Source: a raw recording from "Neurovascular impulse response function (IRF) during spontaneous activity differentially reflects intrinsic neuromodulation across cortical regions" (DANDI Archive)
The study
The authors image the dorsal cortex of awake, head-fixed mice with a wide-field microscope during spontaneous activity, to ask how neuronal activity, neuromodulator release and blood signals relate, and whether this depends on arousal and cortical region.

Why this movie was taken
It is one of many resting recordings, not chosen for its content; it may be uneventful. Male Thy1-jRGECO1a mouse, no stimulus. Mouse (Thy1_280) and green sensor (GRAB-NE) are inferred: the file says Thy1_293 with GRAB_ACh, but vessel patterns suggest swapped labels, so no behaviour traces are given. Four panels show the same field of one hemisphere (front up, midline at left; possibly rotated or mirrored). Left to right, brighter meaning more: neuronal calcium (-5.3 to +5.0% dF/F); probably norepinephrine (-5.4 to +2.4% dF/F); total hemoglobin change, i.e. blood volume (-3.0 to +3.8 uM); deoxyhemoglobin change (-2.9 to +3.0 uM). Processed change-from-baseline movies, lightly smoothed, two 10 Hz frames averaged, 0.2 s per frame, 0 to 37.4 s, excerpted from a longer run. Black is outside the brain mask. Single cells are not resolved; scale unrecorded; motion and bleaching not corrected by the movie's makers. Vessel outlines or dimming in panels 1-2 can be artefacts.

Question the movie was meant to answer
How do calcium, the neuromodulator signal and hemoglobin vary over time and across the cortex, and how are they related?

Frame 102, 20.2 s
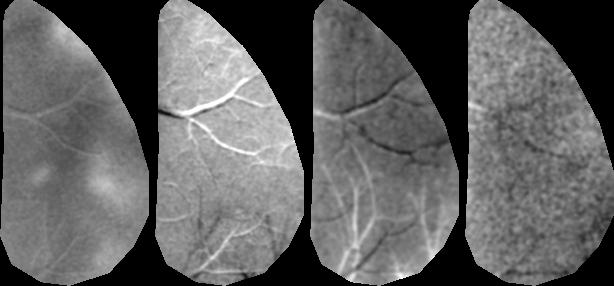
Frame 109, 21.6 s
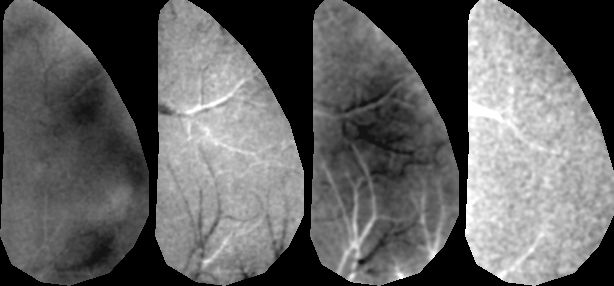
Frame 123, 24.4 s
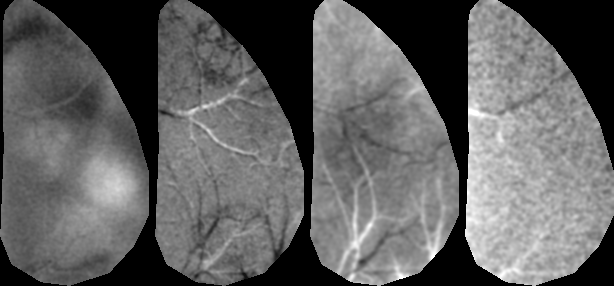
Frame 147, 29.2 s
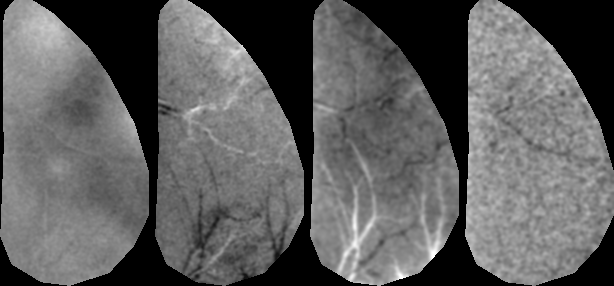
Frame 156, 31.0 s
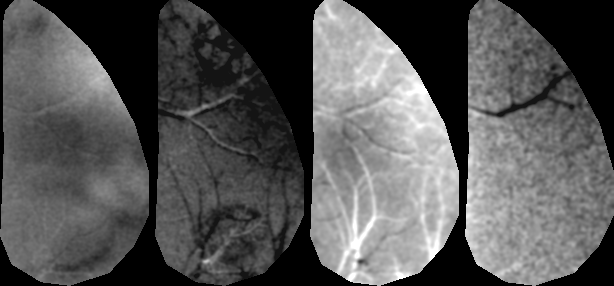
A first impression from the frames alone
The mirror-image green signal lags blood volume by one frame, which pure absorption should not do. Seen, from the notes: correlation is -0.76 at zero lag and -0.82 when green trails by 0.2 s, and green jumps one frame after the blood steps at 19.8 and 33.2 s. Established: light absorption acts without delay. Inference: a frame offset between channels, partial correction that removes the immediate component and leaves a delayed residue, or a real sensor or metabolic component that follows vessel changes.

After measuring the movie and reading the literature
Green signal's lag behind blood: not physiology
The green sensor signal mirrors blood volume with no delay in its main slow swings in this recording, and the apparent one-frame lag arises in fast flicker that may be heartbeat caught at slightly different moments by colours lit in turn, though that cause is untested.

Blood absorbs blue and green light, so a green sensor darkens when vessels fill. The first reader saw this darkening trail blood by one frame, which absorption cannot do.

What would settle the cause could not be run: raw fluorescence, channel times, heart rate or a ligand-insensitive sensor. The mechanism below is therefore inference.

The reported numbers hold: r = -0.77 without shift, -0.81 with green trailing by 0.2 s, and both named steps are there. In this clip the difference is not resolved (bootstrap -0.10 to +0.005).

It is not a fixed delay. Below 0.4 Hz, which holds 59% of green variance, green mirrors blood at -0.94 and is, if anything, 0.07 s ahead. At 0.45-0.9 Hz it trails by 0.10 s. Above 1.4 Hz the two rise together, in 98 of 98 blocks. Across 22 large blood steps green moves oppositely both one frame before and one after, and not at the step. A two-speed description with no shift beats a one-frame shift at four of four cutoffs.

Other movies agree in part. The fast same-sign coupling is in six of six. The raw lag is positive in four of six and reversed in two, including another run of the same mouse. Against my reading, one movie (16124041) is described as well or better by a simple shift, two depend on the cutoff, and a lag term helps in two. A fractional lag at 0.45-0.9 Hz appears in all six, five with significant correlation.

The likely origin is technical. The apparently matching instrument lights its colours in turn over about 100 ms and corrects pointwise in time. In simulation, a fast heartbeat sampled 25 ms apart gives the one-frame lag in 25 of 25 runs, and reverses it when the order is swapped. It does so even with no correction, so faulty subtraction is not required. No clean heartbeat line was found, and a fixed offset predicts similar lags in both slower bands, which the data do not show. Averaging pairs of frames, done in making this movie, can itself enlarge a 0.1 s peak to 0.2 s.

I put a technical residue at 75% and a real sensor or flavin response at 8%. The source paper was not found; the record does not report the lag. The nearest paper opened, PMC11177117, describes the ingredients but, in the parts read, not this lag. Frame-scale timing between green and blood should not be read as physiology in these six clips without raw channels.

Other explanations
1. Whole-frame channel misalignment: ~3%. Needs one constant lag across bands and movies; fails both.
2. Real NE or metabolic (flavin) component following vessel change: ~8%. For: 0.04-0.14 s lag at 0.45-0.9 Hz in 5/6 usable movies and a helpful lag term in two. Against: same-sign coupling above 1.4 Hz in 6/6, inconsistent slow lag, green leading HbO and HbR in the main movie. The necessary mutant-sensor test is unavailable.
3. HbR residue trailing HbT by 0.42 s: ~5%. Adding HbR at zero lag does not help the main movie (0.709 vs 0.710).
4. jRGECO1a crosslight, reported at 3-9% of the 470-nm signal, or neuronal covariance: ~4% for the lag. Calcium adds little in the main movie (0.709->0.712) but a lot elsewhere (0.369->0.573 in 16124003; 0.716->0.837 in 16124041).
5. Sampling variation in 188 frames: ~5% as the whole story; cannot be excluded for the main-movie asymmetry.

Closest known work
Nearest, PMC11177117 (opened in part): same four-colour design with jRGECO1a plus green GRAB sensor, sequential illumination in ~100 ms, pointwise Beer-Lambert correction. Differs: no residual lag described in the passages read.
PMC5003860 (opened, passages): basis of the correction; strobed LEDs, haemodynamic cross-talk, approximate pathlengths, and low-pass filtering at 3-5 Hz to remove heart and breathing noise. No one-frame lag in the passages read.
PMC12119086 (opened, passages): GFP shows that haemodynamic occlusion imitates sensor signals.
PMC5759369 (opened, passages): corrects green flavin fluorescence for blood absorption.
Left as new: only the frequency-dependent size and sign of the residue in six clips, a technical description.

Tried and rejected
Constant one-frame delay: rejected. Display clipping: at most 0.5% of pixels. Repeated or frozen frames: none; smallest frame difference well above zero in each panel. Local vessel or edge effect: same in-phase sign above 1.4 Hz in 98/98 blocks. HbR or calcium as cause in the main movie: no gain. Clear heartbeat spectral line: NOT obtained; main HbT peak above 0.9 Hz was at 1.01 Hz with green coherence 0.30, so aliased heartbeat is inferred. My first simulation used too large a heartbeat and was redone. My earlier wording that the correction adds the fast term back is withdrawn, as uncorrected offset sampling can do it.
Excerpting and averaging: two 10 Hz frames are averaged per displayed frame; in simulation the native-rate peak is often 0.1 s where the averaged peak is 0.2 s, and sometimes differs in sign. Averaging can thus create or enlarge the one-frame figure. Spatial smoothing does not act on time. The 37-s excerpt limits precision.

